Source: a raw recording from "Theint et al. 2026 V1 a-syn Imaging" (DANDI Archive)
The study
Lewy body dementias involve alpha-synuclein aggregates in cortical neurons and impaired visual perception. Thy1-jRGECO1a mice were injected in primary visual cortex (V1) with alpha-synuclein pre-formed fibrils, which seed such aggregates, or a control solution, and imaged awake through a cranial window over the following months.

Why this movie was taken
It is one of many recordings of spontaneous or grating-evoked activity, collected to compare neuronal activity between treatments and over time. Here the awake, head-fixed mouse faces a black screen 5 months after injection; the file does not say which injection it got. Two-photon imaging, upper layers of V1, depth not given. The red calcium indicator jRGECO1a brightens in neurons and their processes when they fire; aggregates are not reported. Left: fluorescence. Right: same field, dF/F against each pixel's 30th percentile in this clip, black 0% to white +60%; faint flickering grain is photon noise. Pixels 1.1 µm; each panel about 410 µm wide. Excerpt of 59.6 s (raw frames 1358-1957 of 3000, 10 Hz), four averaged per frame (0.4 s), so fast events are blurred. Rigidly aligned and smoothed; motion in depth remains; bleaching uncorrected. No stimulus events.

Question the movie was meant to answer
Which neurons and processes in this field are spontaneously active without visual stimulation, how often, and where?

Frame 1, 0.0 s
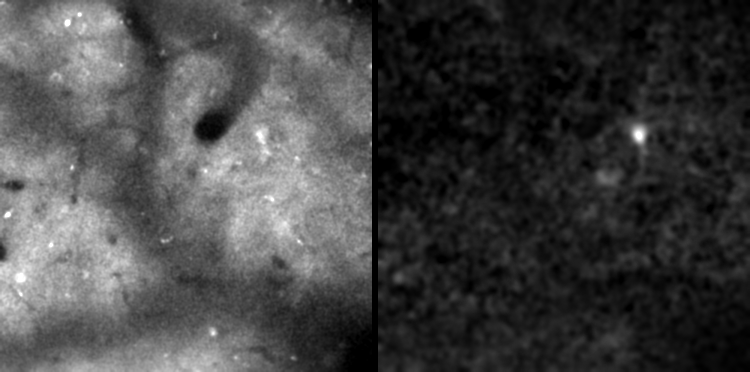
This is the upper layers of primary visual cortex in an awake mouse. Excitatory neurons expressing jRGECO1a sit in a felt of dendrites and axons, which gives the diffuse glow. The dark round profile with a shadowed trail is a vessel, probably turning into or out of the imaging plane. When a neuron fires, voltage-gated channels admit calcium, which binds the indicator and brightens it; pumps and exchangers then clear the calcium over hundreds of milliseconds or longer. With only a black screen, firing should come from recurrent cortical drive, thalamic input and arousal or movement. The recording asks which cells do this and how often, as a baseline for learning whether seeded alpha-synuclein changes activity; this animal's treatment is unknown.

At this moment activity is sparse. One compact structure beside the vessel, about 15 µm across, holds high calcium, and a faint process leaves it for roughly 25 µm, so it is probably a soma with a proximal dendrite, caught during or just after firing. About 55 µm away a weaker, broader patch is also raised, perhaps a cell partly out of focus or local neuropil. The remaining tissue sits near baseline. Many steady bright puncta show no matching rise, so brightness alone does not mark activity; some may be indicator accumulated in lysosomes, as reported for jRGECO1a elsewhere.

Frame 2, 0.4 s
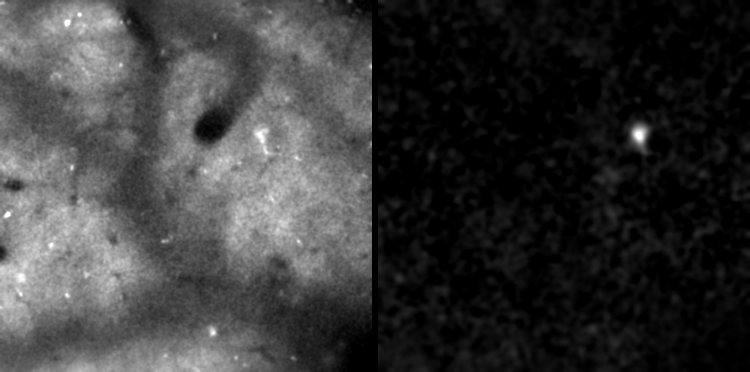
The neuron beside the vessel still holds high calcium 0.4 s later, with no sign of recovery. It has probably fired again, or a burst loaded it with calcium faster than pumps and exchangers can remove it. jRGECO1a's own unbinding could prolong the signal a little, and because the core is at the top of the display range, a small rise or fall there would not show.

The stretch of process next to the soma keeps its signal and stands out better against dimmer surroundings, while its fainter far end is lost. That need not be calcium retreating toward the soma: the whole field dims by about 5% in the same step, and a weakly loaded distal dendrite would sink into it first. The fine structure of the tissue otherwise stays the same, so a depth shift is not needed to explain this.

The weaker patch has faded almost to background along with the surrounding neuropil. A brief shared input to dendrites and axons may have ended, though a general change in brightness could contribute. No second cell has clearly joined, so activity remains confined to this one neuron.

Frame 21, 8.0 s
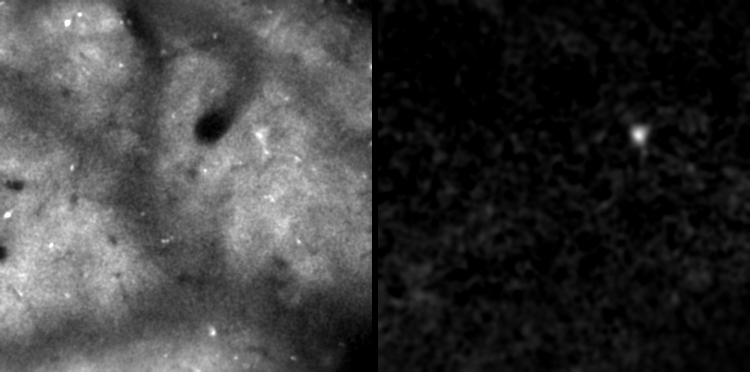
The neuron beside the vessel cleared its calcium, fell silent and was then driven again twice, so it fires in repeated bursts. The first decline was not smooth: the signal dipped at 0.8 s, rebounded at 1.2 s, rose slightly again at 2.8 s and met background by about 3.2 s. In Thy1-jRGECO1a lines the signal halves within about 0.1 to 0.2 s of a response ending (PMC6181368), so further spikes probably stretched this tail.

From 5.2 s the soma loaded over about a second, came close to its opening peak at 6.4 s and emptied by 7.6 s. A separate burst then raised it again within one 0.4 s step at 8.0 s, and a faint stretch of the process brightens with it, supporting a proximal dendrite. The vessel and the puncta around the cell hold their appearance throughout, making a depth shift an unlikely cause.

The patch about 60 µm away shows only faint rises, notably at 6.8 s, too close to noise to call firing. No other cell clearly joins, which argues against a field-wide synchronous event at these moments.

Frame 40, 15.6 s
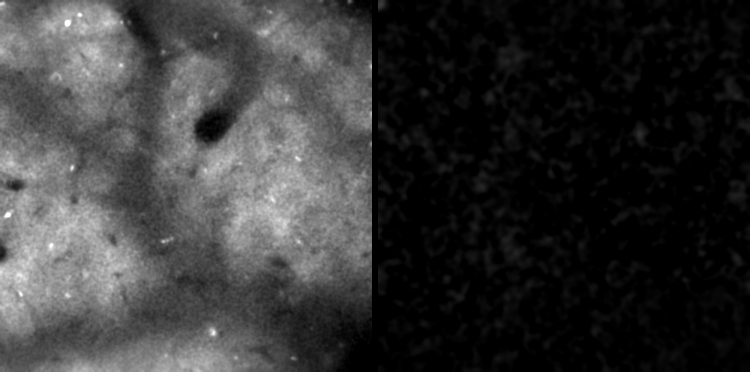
The neuron beside the vessel keeps firing in short episodes. Still high at 8.4 s, it empties by 9.2 s, reloads sharply at 10.4 s and stays high through 12.0 s, as expected if spiking continues for about 1.6 s. It falls away by 12.8 s, jumps again at 14.4 s and is almost at baseline by 15.6 s. That means at least two fresh rises, probably bursts from recurrent or arousal-linked input. The adjoining process follows the soma faintly at 12.0 and 14.4 s, as expected if spikes also load the proximal dendrite.

The losses take about 0.8 to 1.2 s, quicker than the opening decline, which small extra rises had prolonged. This pace is easily fast enough for the indicator, whose signal halves within about 0.2 s in Thy1-jRGECO1a lines (PMC6181368). Puncta around the cell keep their brightness as it dims, so these are more likely silences than departures from focus. At 13.2 s a weak, diffuse signal lies about 10 µm toward the process, perhaps residual dendritic calcium or local neuropil.

No other cell convincingly joins; the patch about 60 µm away stays near noise.

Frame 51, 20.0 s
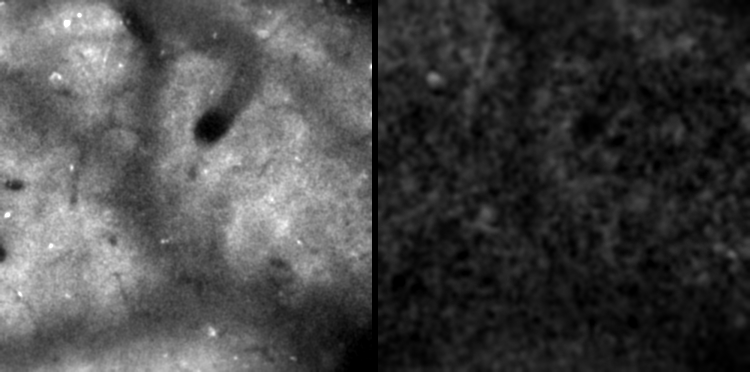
A second probable neuron becomes active, and then much of the field brightens together. Far from the vessel, a ring open on one side and about 12 µm across, probably a soma whose nucleus excludes indicator, was already faintly visible as an arch in fluorescence. Its signal rises faintly at 16.4 s, strongly from 16.8 to 17.6 s, and is lost by 18.4 s through an intermediate step at 18.0 s. Nearby puncta and fine profiles do not change with it, so this is probably a burst and its clearance rather than a focus change. The cell near the vessel is modestly raised at 16.4 to 17.6 s and quiet by 18.0 s, so the two may share drive, though one overlap cannot establish that.

At 20.0 s the neuropil rises broadly but weakly, by about 7%, the ring is raised again, and a thin process about 90 µm long, probably a dendrite or axon, appears. The vessel-side cell does not visibly join. Arousal or body movement could excite many inputs at once, but movement also shifts the brain, and fine structure across the field begins to change here, so I would not yet call this a population event.

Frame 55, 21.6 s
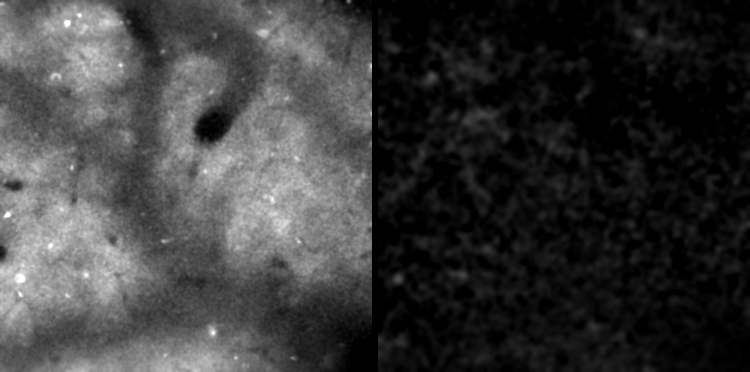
The neuropil receives what is probably a brief volley of shared input, then quiets within about a second. The weak rise seen at 20.0 s peaks at 20.4 s, strongest in the felt of dendrites and axons on one side of the vessel and less elsewhere. It is clearly lower by 20.8 s and near baseline by 21.6 s, about the pace expected as calcium is cleared and jRGECO1a releases it. Most steady puncta hold at the peak, so a brief population input now seems more likely than at 20.0 s.

The ring-shaped soma fades more gradually, remaining visible until 21.2 s and faint at 21.6 s, consistent with a few spikes. The vessel-side neuron does not join.

Movement still contributes: the long process dims, partly returns and is lost again, while a bright body far from the vessel emerges in raw fluorescence from 20.8 s, probably entering focus. Tissue beyond the vessel also darkens more than the rest, so part of the final fall may not be calcium.

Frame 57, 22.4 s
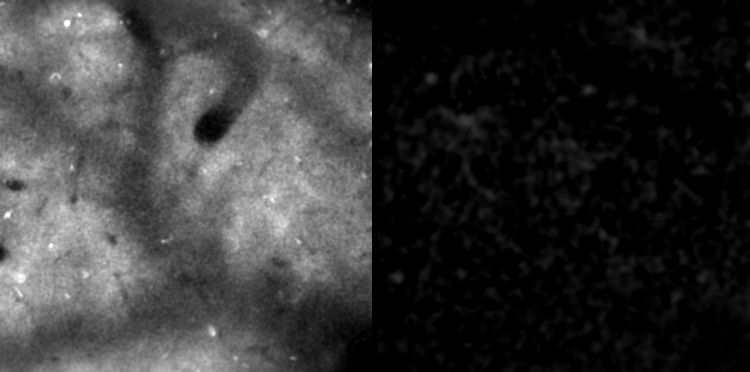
The cortex settles back to its quiet baseline, with no new firing evident. Most of the remaining neuropil signal, already faint, is lost between 21.6 and 22.0 s, consistent with calcium clearance and jRGECO1a unbinding after the shared input ends. The vessel looks much the same over that first step, so clearance probably contributes. By 22.4 s, however, its shadowed trail darkens, a thin dark profile beside it disappears and nearby puncta weaken, so tissue has probably shifted in depth; the final dimming cannot be read as calcium alone.

A patch of neuropil about 140 µm from the vessel remains slightly raised, with a thin, forked process roughly 60 µm long leading away. It keeps its position at all three times, so it is probably a real dendrite or axon rather than grain, though residual calcium and a focus change are both possible. Two compact bodies also stay faintly raised without a fresh rise. The vessel-side neuron remains silent.

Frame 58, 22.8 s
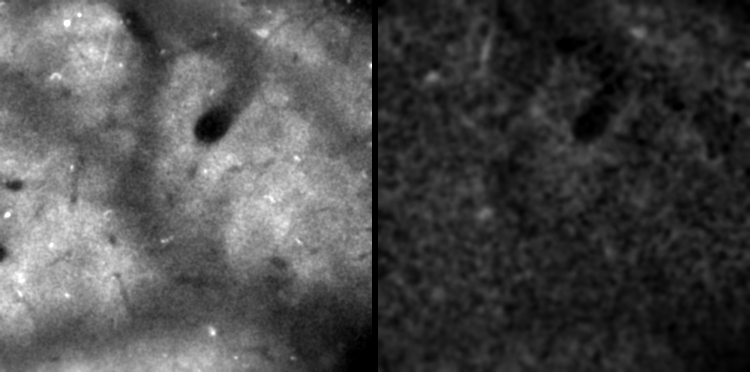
The neuropil brightens again within 0.4 s, so the quiet at 22.4 s was brief. The rise is weak and fairly even across the field, without the one-sided bias of the 20.4 s peak. Shared input, perhaps linked to arousal or movement, could load many dendrites and axons this fast. The vessel stays dark against the raised tissue, which argues against a uniform brightness change.

Depth movement is at least as plausible. A straight process about 40 µm long, probably a dendrite or axon, appears in raw fluorescence as well as in the activity signal, while fine dark profiles elsewhere sharpen or emerge and the vessel's shadowed trail changes. The forked process is no longer distinct. I would therefore not count this as a second population event unless it peaks and decays like the first.

One compact body stays raised and another appears far from the vessel, possibly firing or entering focus. The vessel-side neuron shows no clear burst.

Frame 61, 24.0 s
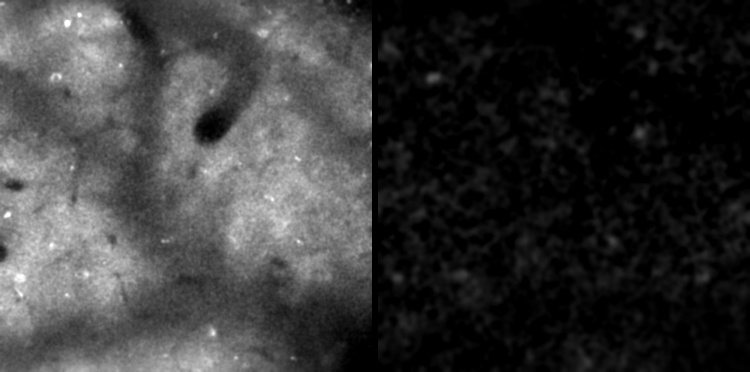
The neuropil's second rise ends within about a second: it holds through 23.2 s, falls clearly by 23.6 s and is near baseline at 24.0 s. A second brief volley of shared input, followed by calcium clearance and jRGECO1a unbinding, would look like this. It is less secure than the first, because steady bright puncta brightened by a similar 7 to 10% at the peak, whereas they did not at 20.4 s. The fall is uneven: tissue around the vessel dims first, while neuropil farther away lingers.

Depth movement also prevents a firm count. The vessel's shadowed trail darkens again, and the straight process fades in fluorescence as well as dF/F. Several bright bodies far from the vessel stay raised or sharpen as the neuropil dims, as expected while the focal plane is displaced.

One of these is the ring-shaped soma that was active at 17.2 s, now outlasting the neuropil. It may be firing again, but here its rise coincides with the shift, so prolonged calcium and a focus change both remain possible. A second compact body fades with the neuropil. The vessel-side neuron shows no burst.

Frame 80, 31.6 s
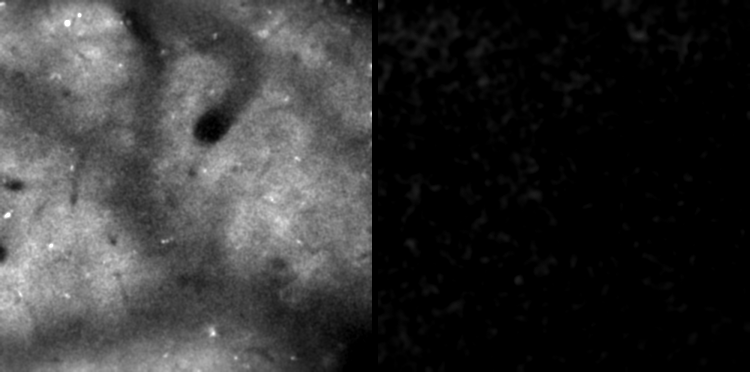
The vessel-side neuron fires again, in two separate bursts, while the surrounding cortex is quiet, so this looks like private firing rather than a shared volley. The active body has the same place, tapered shape and descending process as before. It is faint at 24.0 and 24.4 s, peaks at 24.8 s, drops almost to baseline by 25.6 s, peaks again more weakly at 26.4 s and is gone by 27.2 s. Calcium was therefore cleared between the bursts.

Meanwhile much of the field sinks below its baseline, by about 5% at 24.4 s and 7% at 25.6 s. This could be reduced neuropil input, movement or a change in brightness; baseline here includes ordinary ongoing activity.

The neuropil then rises weakly to about 28.4 s, more on one side of the vessel at 28.8 s, stays low and diffuse, and is near baseline by 31.6 s. This suggests weak, sustained input, perhaps arousal-linked, though slow drift in brightness or depth could mimic it.

The ring-shaped soma loses its signal by 24.4 s and a bright body elsewhere fades too, as focus returns, so its earlier persistence was not necessarily calcium.

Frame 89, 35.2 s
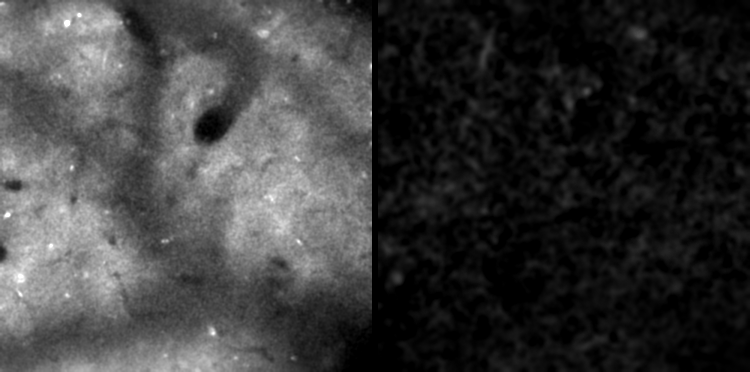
The cortex stays mostly quiet: no neuron-sized body shows a sustained rise like the one at 26.4 s. The neuropil is weakly raised at 32.0 s, mainly on one side of the vessel, then the whole field drops about 7% below baseline at 33.2 s and climbs back within about a second, up again on that side at 34.0 s and faint but even at 35.2 s. Small volleys of input onto dendrites and axons could produce the rises, but they are close to noise and I would not count them. The drop is equally large in the vessel's shadowed trail and in the tissue, and fine structure barely changes across it, so a change in brightness or shading is as likely as a lull in input. A compact spot far from the vessel brightens at 33.6 and 34.0 s and is weak by 34.4 s, too brief and small to call a firing cell.

A straight process about 40 µm long, probably a dendrite or axon, emerges at 34.4 s and persists at 35.2 s. It may be calcium-loaded. By 35.2 s, though, a thin dark profile, probably a capillary, has shrunk to a dot, and a bright body far from the vessel has sharpened, so a depth shift probably explains much of this last change.

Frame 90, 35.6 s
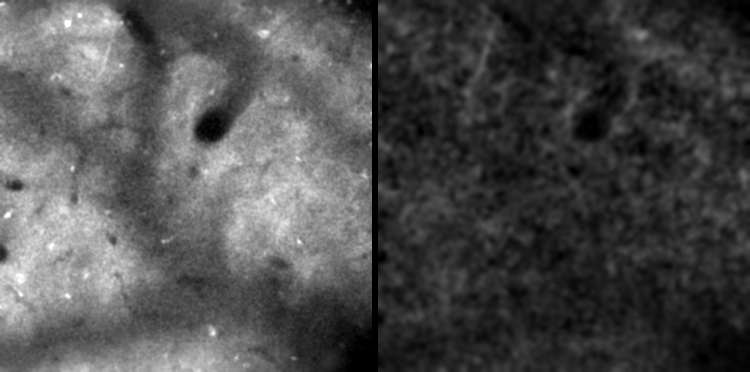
The neuropil brightens across nearly the whole field within 0.4 s, probably because a shared volley of input loads many dendrites and axons with calcium at once. The vessel lumen and a small dark profile below it stay low, so a uniform brightness gain is unlikely. No neuron-sized body stands out: spikes may be spread thinly over many cells, or the input may be largely subthreshold for local somata. One compact body far from the vessel stays raised, while another fades.

The straight process now extends for roughly 80 to 90 µm and is clear in fluorescence too. A long process also appeared with the broad rise at 20.0 s, and a shorter one at 22.8 s, so neuropil rises and focus shifts recur together, as expected if the mouse moves or becomes aroused. The thin dark capillary profile reappears and a faint edge brightens along the vessel's trail, so tissue has shifted. Decay over the next second would favour calcium.

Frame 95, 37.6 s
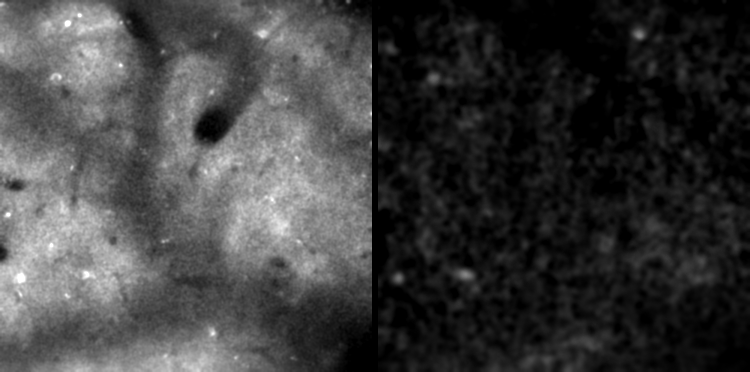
The neuropil's third broad rise peaks at 36.0 s, at about 14% above baseline, then settles in two stages: it falls by a third at 36.4 s, holds there through 37.2 s and drops to near baseline by 37.6 s. A shared volley of input could begin this way, but the test set in the last note is only partly met. In Thy1-jRGECO1a lines the signal halves within about 0.2 s of a response ending (PMC6181368), so a plateau of almost a second needs continuing input or another cause.

Depth movement is a strong candidate. Fine structure across both halves of the field departs further from its earlier appearance at 36.0 to 37.6 s than at any time before, and small bright puncta brighten by about 5 to 9%. At the peak, a bright line borders the vessel's trail and the lumen's dark signal becomes lopsided, as expected if the vessel shifted, so that line is probably not a firing process.

Four compact bodies far from one another stay raised as the neuropil fades. Three appear together here and at 20.8 to 24.0 s, so they are probably steady structures entering focus. The fourth is the ring-shaped soma of 17.2 s, in which firing and focus cannot be separated here. The straight process fades out, and no neuron shows a convincing burst.

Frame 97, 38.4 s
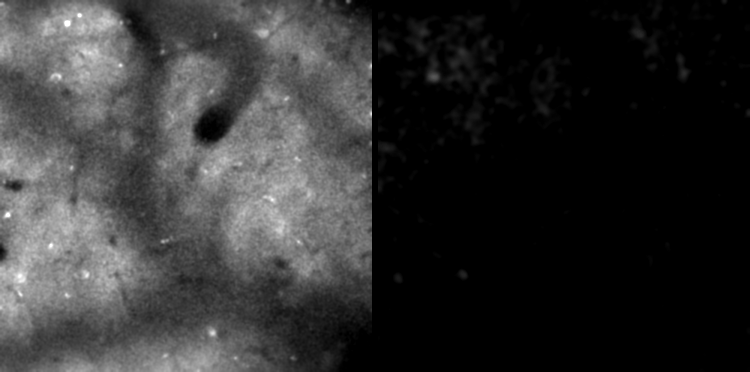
The neuropil signal drops sharply, and the cause cannot be told from this movie. It first sinks slightly at 38.0 s, as expected for the last calcium clearing. Within the next 0.4 s most of the field falls to about 5% below baseline, while tissue on one side, beyond the vessel's trail, stays near or slightly above it. Because baseline is set within ordinary ongoing activity, and the field fell as far at 25.6 and 33.2 s, the drop does not by itself exceed what quieter dendrites and axons could do.

A new depth shift is not evident: fine structure keeps its displaced appearance from 38.0 to 38.4 s. A uniform loss of laser power or gain would not spare one side. Shading by a widening surface vessel could be one-sided but would usually develop more slowly. A pause in input that affects most but not all of the patch is also possible.

Three of the compact bodies fade, fitting focus beginning to return, whereas the ring-shaped soma holds its signal. No neuron visibly bursts, but a weak response in the dimmed region could be hidden.

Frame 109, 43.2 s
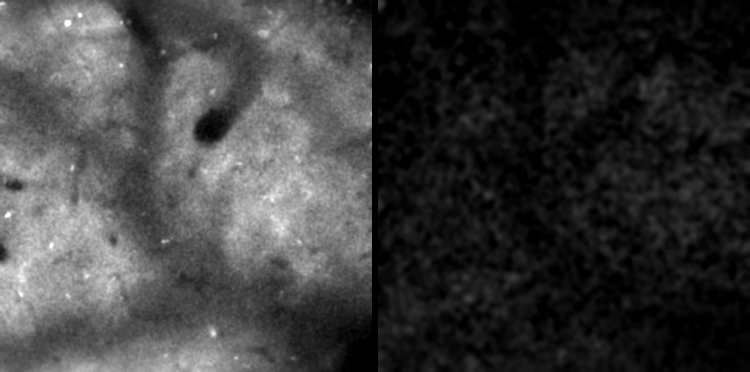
The ring-shaped neuron probably fires again while the surrounding neuropil is low. Its signal rises from 39.2 s, peaks at 40.0 to 40.8 s at almost 30% above its surroundings and falls by 41.6 s. The tissue was meanwhile drifting back toward its earlier focus and the other compact bodies were fading or staying weak. A focus change should have dimmed the soma too, so spiking is the better explanation, and its dimming in fluorescence afterwards is what calcium clearance would produce.

The neuropil does not recover smoothly from the drop at 38.4 s. It climbs slowly to 40.8 s, dips again to about 6% below baseline at 41.2 s, reaches baseline at 42.4 s, dips once more at 42.8 s and then rises within 0.4 s to weakly above baseline at 43.2 s, across nearly the whole field. Dendrites and axons may be receiving input again after a quiet spell. The repeated dips, also seen in the vessel's trail, could equally come from small movements or changes in shading. No other neuron shows a convincing burst.

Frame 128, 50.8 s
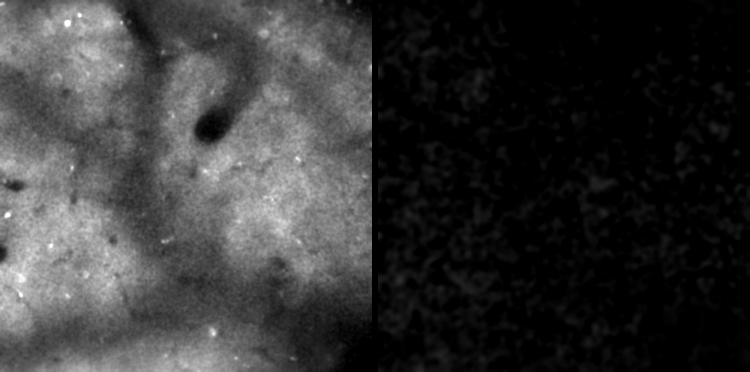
The neuropil wavers weakly around baseline with no sign of strong neuronal bursts, so the cortex appears mostly quiet. A faint, broad rise of about 5 to 6% runs from 43.6 to 44.4 s and subsides at 44.8 s, and the tissue is back at baseline by 48.4 s. A second, of about 4%, lasts from 49.6 to 50.4 s and is lost by 50.8 s. Small volleys of input onto dendrites and axons are possible, but both rises are far weaker than the 36.0 s peak.

At 49.6 s the vessel's trail rises little while the neuropil on either side is raised, as expected where little indicator lies under the vessel, though movement or vessel dilation could also deepen the shadow. The thin capillary profile shortens by 50.8 s, so that last loss is not simply calcium clearance.

A faint body about 15 µm across, roughly 85 µm from the vessel lumen, rises over 46.8 to 47.6 s, strongest at 47.2 s; a few spikes are possible, but the signal is weak. The ring-shaped soma is also slightly raised at 46.8 and 47.2 s. Other compact rises match bright structures that have come and gone with focus.

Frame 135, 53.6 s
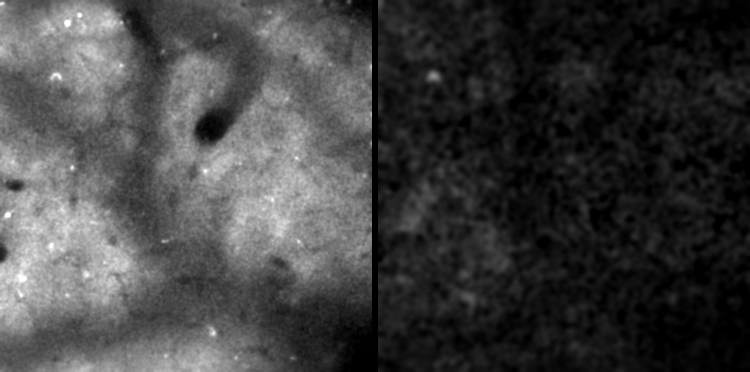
The cortex shows one probable brief firing event and the start of another, against weak changes in the neuropil. A neuron-sized body about 240 µm from the vessel lumen is faint at 51.2 s, clear at 51.6 s, about 20% above its surroundings, and nearly gone by 52.0 s. No matching bright structure sharpens in fluorescence, so a few spikes are plausible, though one clear frame is thin evidence. The neuropil rises weakly with it, and a process about 50 µm long shows only at 51.6 s.

Most tissue then sinks by about 5% within 0.4 s, to just below baseline, and recovers over about a second. The drop is small and fine structure stays steady across it, so a short lull in input is as reasonable as movement.

The ring-shaped soma brightens stepwise from 52.4 s and stands more than 20% above its surroundings by 53.6 s. Focus is steady over this rise and its neighbours do not change with it, so it is probably firing again.

By 53.6 s, neuropil far from the main vessel rises in patches, possibly local input reaching dendrites and axons. Its decay is needed to judge that.

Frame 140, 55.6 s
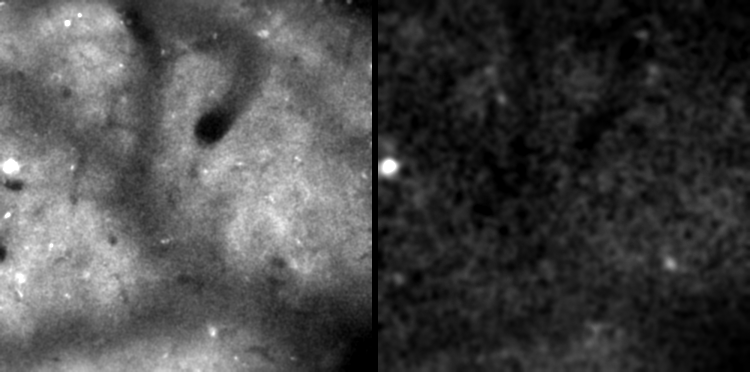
A neuron-sized body probably begins a sustained burst, giving the strongest local calcium rise since the opening seconds. About 15 to 20 µm across and next to a small dark capillary profile far from the main vessel, it is absent at 54.0 s, clear at 54.4 s and at the top of the display range from 54.8 to 55.6 s. Repeated spikes adding calcium faster than pumps remove it would explain this. A faint patch beside it could be a proximal dendrite. The capillary profile and the rest of the field keep their appearance, which favours firing over a focus change. Its decay will help decide.

The ring-shaped soma clears as this neuron loads: still raised at 54.4 s, it is weaker at 54.8 s and gone by 55.2 s, as expected when its spiking stops. A small body beside another dark capillary profile, beyond the vessel's trail, appears at 55.2 s and is distinct at 55.6 s, possibly a few spikes.

The patchy neuropil signal of 53.6 s changes into a weak, broad rise of about 7% at 54.4 s, which dips at 54.8 s and returns by 55.6 s. The neuron holds its signal through the dip, so it is not merely neuropil.

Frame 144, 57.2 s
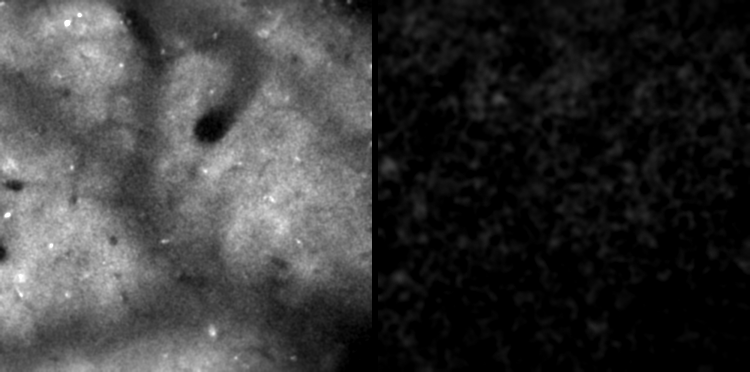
The neuron beside the small capillary stops its burst and clears its calcium, which supports firing over a focus change. Its signal is still at the top of the display range at 55.6 s, lower at 56.0 s, clearly weaker at 56.4 s, faint at 56.8 s and nearly gone at 57.2 s. A stepwise fade over about 1.5 s fits a few tapering spikes followed by calcium removal and jRGECO1a unbinding, and the capillary profile and nearby puncta stay in place throughout. The soma also dims in fluorescence, so its intense brightness at 55.6 s was mostly calcium. I would count this as one of the clearest bursts in the excerpt.

The other compact bodies behave differently. The small one beside another capillary is already much weaker at 56.0 s, so it was a brief event at most. One far from the vessel peaks at 56.0 s against a steadily bright structure, so a change of focus there cannot be excluded.

The neuropil's broad rise, still about 7% at 56.0 s, drains over the next second and reaches baseline by 57.2 s. This gradual loss fits shared input tapering off and calcium clearing, without a drop that would require movement.

